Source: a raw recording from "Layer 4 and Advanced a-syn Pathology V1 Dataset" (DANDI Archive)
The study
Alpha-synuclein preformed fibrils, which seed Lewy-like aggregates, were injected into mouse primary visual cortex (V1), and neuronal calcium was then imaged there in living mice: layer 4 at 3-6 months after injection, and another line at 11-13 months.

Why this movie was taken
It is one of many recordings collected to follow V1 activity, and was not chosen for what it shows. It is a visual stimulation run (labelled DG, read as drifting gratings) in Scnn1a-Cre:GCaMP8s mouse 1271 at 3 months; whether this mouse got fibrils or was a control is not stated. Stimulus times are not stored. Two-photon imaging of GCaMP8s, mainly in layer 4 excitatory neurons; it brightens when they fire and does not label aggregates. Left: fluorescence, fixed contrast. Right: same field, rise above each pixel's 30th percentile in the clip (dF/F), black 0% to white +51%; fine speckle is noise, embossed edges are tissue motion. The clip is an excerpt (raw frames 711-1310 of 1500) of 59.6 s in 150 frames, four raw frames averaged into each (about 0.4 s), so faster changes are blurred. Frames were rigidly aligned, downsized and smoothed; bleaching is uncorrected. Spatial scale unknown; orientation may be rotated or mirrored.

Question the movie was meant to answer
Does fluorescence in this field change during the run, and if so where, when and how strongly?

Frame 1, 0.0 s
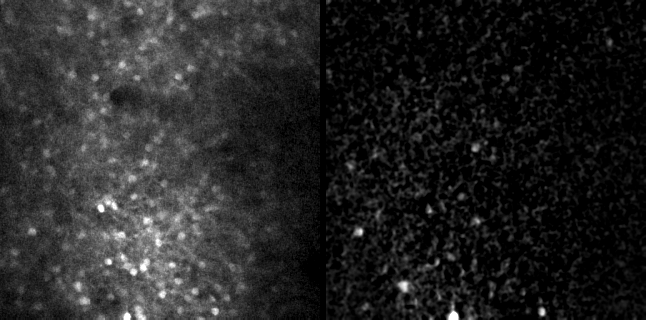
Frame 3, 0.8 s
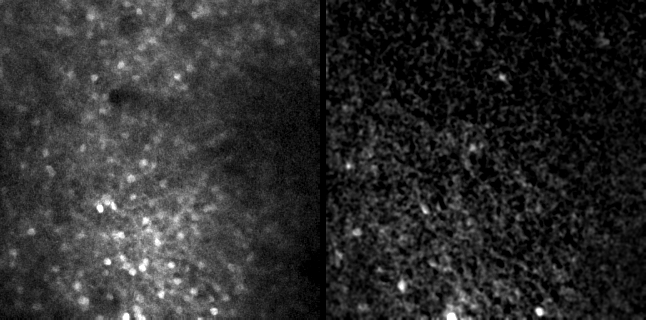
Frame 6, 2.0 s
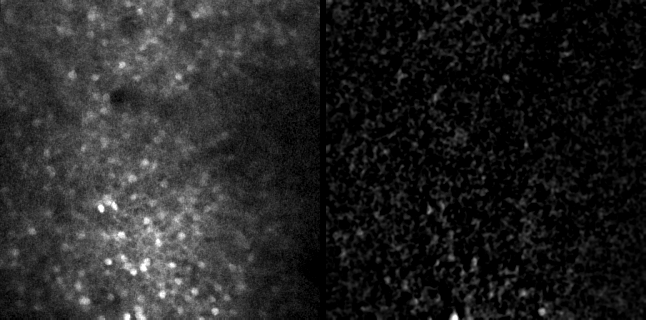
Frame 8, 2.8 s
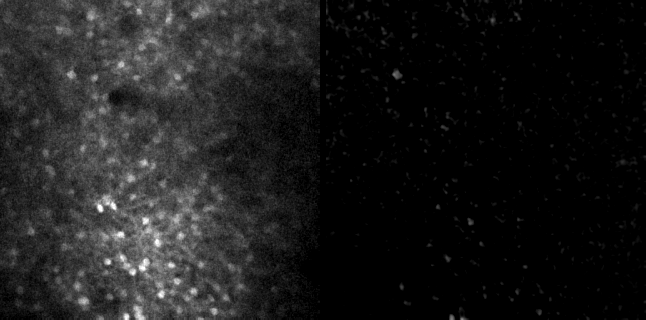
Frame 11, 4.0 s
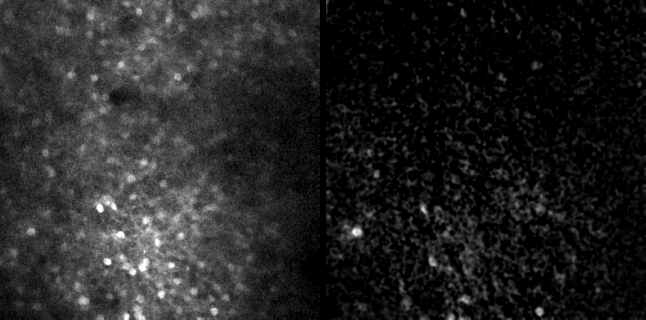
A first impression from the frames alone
The same scattered neurons reappear together at 0, 28.8 and partly 45 s. Seen: four well-separated somata raised at 0.0 s are raised together again at 28.8 s. At 45.6 s three of them are raised (the soma near the hole is not clear), and at 8.4 s the flank soma and the soma near the hole show weaker rises. At 4.0-4.8 s the flank soma fires strongly without the soma near the hole, so the group is not obligatory. The notes treated these as separate bouts. The full or partial recurrences are separated by roughly whole numbers of 4 s cycles. Inference: a recurring ensemble, either cells sharing stimulus preference or a recurrent layer 4 assembly.

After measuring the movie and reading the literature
Four scattered V1 neurons brighten together twice
Four well-separated nerve cells in a mouse's visual cortex brightened together at the start of a one-minute clip and again about 28 seconds later, more than chance would give, but many other sets of four cells do as well and whether shared grating responses or internal activity caused it cannot be tested here.

In visual cortex, cells with similar preferences lie scattered among others, so one grating can light up a sparse set of distant neurons. The reader saw four separated somata bright at 0 s, again at 28.8 s, and partly at 8.4 and 45.6 s.

The pixels agree. All four cells rise together in two bouts of one clip, by 0.24-0.52 at 0 s and 0.32-0.52 at 28.8 s, against noise of 0.04-0.05. At 45.6 s three of four rise; at 4 s the near-hole cell stays silent. After alignment and removal of global signal, their mean correlation is 0.46, beyond circular shifts. It survives dropping the defining bouts (0.38) and appears in either half of the pixels. Averaging hides timing finer than 0.4 s and the excerpt cuts the first bout, but neither could create the event.

The group is not special. About 870 of 292,825 quartets correlate as well, and the best quartet in shuffled data reaches the same value on average. Without these cells, population resemblance between 0 and 28.8 s is modest: 0.21 by frame, 0.15 by cycle. Similarity exceeds shuffles in all six movies, which shows correlated cells, not repeated patterns as such.

The cause is untested, because stimuli and behaviour are not stored. The field pulses every 4 s, at nearly the same clock phase in six of six recordings, weakly in one. In this movie the pulse scales with tissue brightness, so it is not added screen light. I infer a grating timetable. The step from field to quartet is weaker. Seventeen of 20 onsets fall in one half of the clock, but merging simultaneous onsets leaves 8 of 11 (p=0.34) or 10 of 12 (p=0.09), and the cells still co-vary within cycles (0.32) once cycle means and average time course are removed. No stimulus order could be recovered. Shared stimulus drive stays my best guess at about one in two; shared fluctuations and arousal take most of the rest.

The companion run of this mouse shows the same tissue shifted, but the shared strip excludes all four cells. Nothing can be said about fibrils, since treatment is not stated.

No source paper was found. Recurring co-active groups under gratings are established in layer 2/3 (PMC8376248), and tuning and trial-to-trial co-variation are known, separable contributors (PMC4040453). What is left is a small instance in a mainly layer 4 line. Stimulus logs would decide between shared preference and internal activity.

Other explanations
1. Shared trial-to-trial fluctuation or recurrent layer 4 assembly, not tied to stimulus identity (about 25%). For: within-cycle residual 0.32, fast residual 0.42. Against: partial membership at 4 and 45 s; one of about 870 equally correlated quartets. Co-activity cannot show connections; untested.

2. Arousal, running or slow state (about 20%). For: slow-band r 0.36 (p=0.02); bouts span successive cycles, about 27-34 and 44-50 s. Against: the fast part is as strong, and global signal was regressed. Behaviour not stored; untested.

3. Processing or optical artefact (about 3%). Excerpting cut the first bout and set which recurrences are visible; averaging four raw frames makes events within 0.4 s look simultaneous, so order or synchrony finer than that is unknown; the 30th-percentile baseline sets dF/F size. None of these makes four distant cells rise together 28 s apart. Projection does not apply: single plane. Neuropil, motion and pixel-split checks pass.

4. Chance: coincidence of these four cells alone is rejected (p<0.001), but with a search over all quartets a similar best correlation is expected (about 2% as full explanation, given hold-out r 0.35-0.38).

Fibril pathology: untestable; this mouse's treatment is not stated.

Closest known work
Nearest: PMC8376248 (opened by passages). Layer 2/3 mouse V1; spontaneous and grating-evoked ensembles recur above shuffles within and across days. Same: V1 cells repeatedly co-active during grating runs, above shuffled data. Differs: layer 2/3, known stimulus times, many repeats, healthy mice. Left as new here: only an instance in a mainly layer 4 line, with 2 full bouts, in one mouse of unknown treatment.

PMC4040453 (opened by passages): mouse V1, separates tuning similarity from noise correlation. Same two sources of co-activity; differs in having known stimuli.

PMC8643497 (opened by passages): striatal fibril seeding, layer 2/3 somatosensory cortex; pairwise correlations raised during whisking only. Differs in area, layer, age and having controls; no recurring groups in the passages read.

PMC6971207 (opened by passages): layer 4 V1 calcium imaging with gratings, partly in Scnn1a-Cre; no ensemble recurrence in the passages read.

PMC10684504 (opened by passages): V1 activity vectors compared by cosine similarity; 3 s gray and 3 s phase-reversing gratings, healthy mice.

PMC11015011 and PMC5955581 (not opened; entries): V1 ensembles and co-varying groups under visual stimuli.

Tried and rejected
- Fixed-order stimulus sequence: no similarity peak at any cycle lag beyond neighbours.
- Stimulus blocks of 4, 6, 8, 9 or 12: no consistent within- versus across-block difference.
- Whole-4-s spacing as evidence for an ensemble: by onset 7.6 to 27.6 s is 5.0 cycles and 27.6 to 44.4 s is 4.2; by the named times 0 to 28.8 s is 7.2 and 8.4 to 28.8 s is 5.1. Only roughly whole, and any evoked event would show it.
- Quartet locking to the 4 s clock: not established once simultaneous onsets are merged; amplitude only at the 0.70-0.94 percentile among periods.
- Following the quartet into the companion run: overlap too small. My first search missed the offset because it lay outside its range.
- Monitor light leak as the 4 s rhythm: rejected in the main movie.

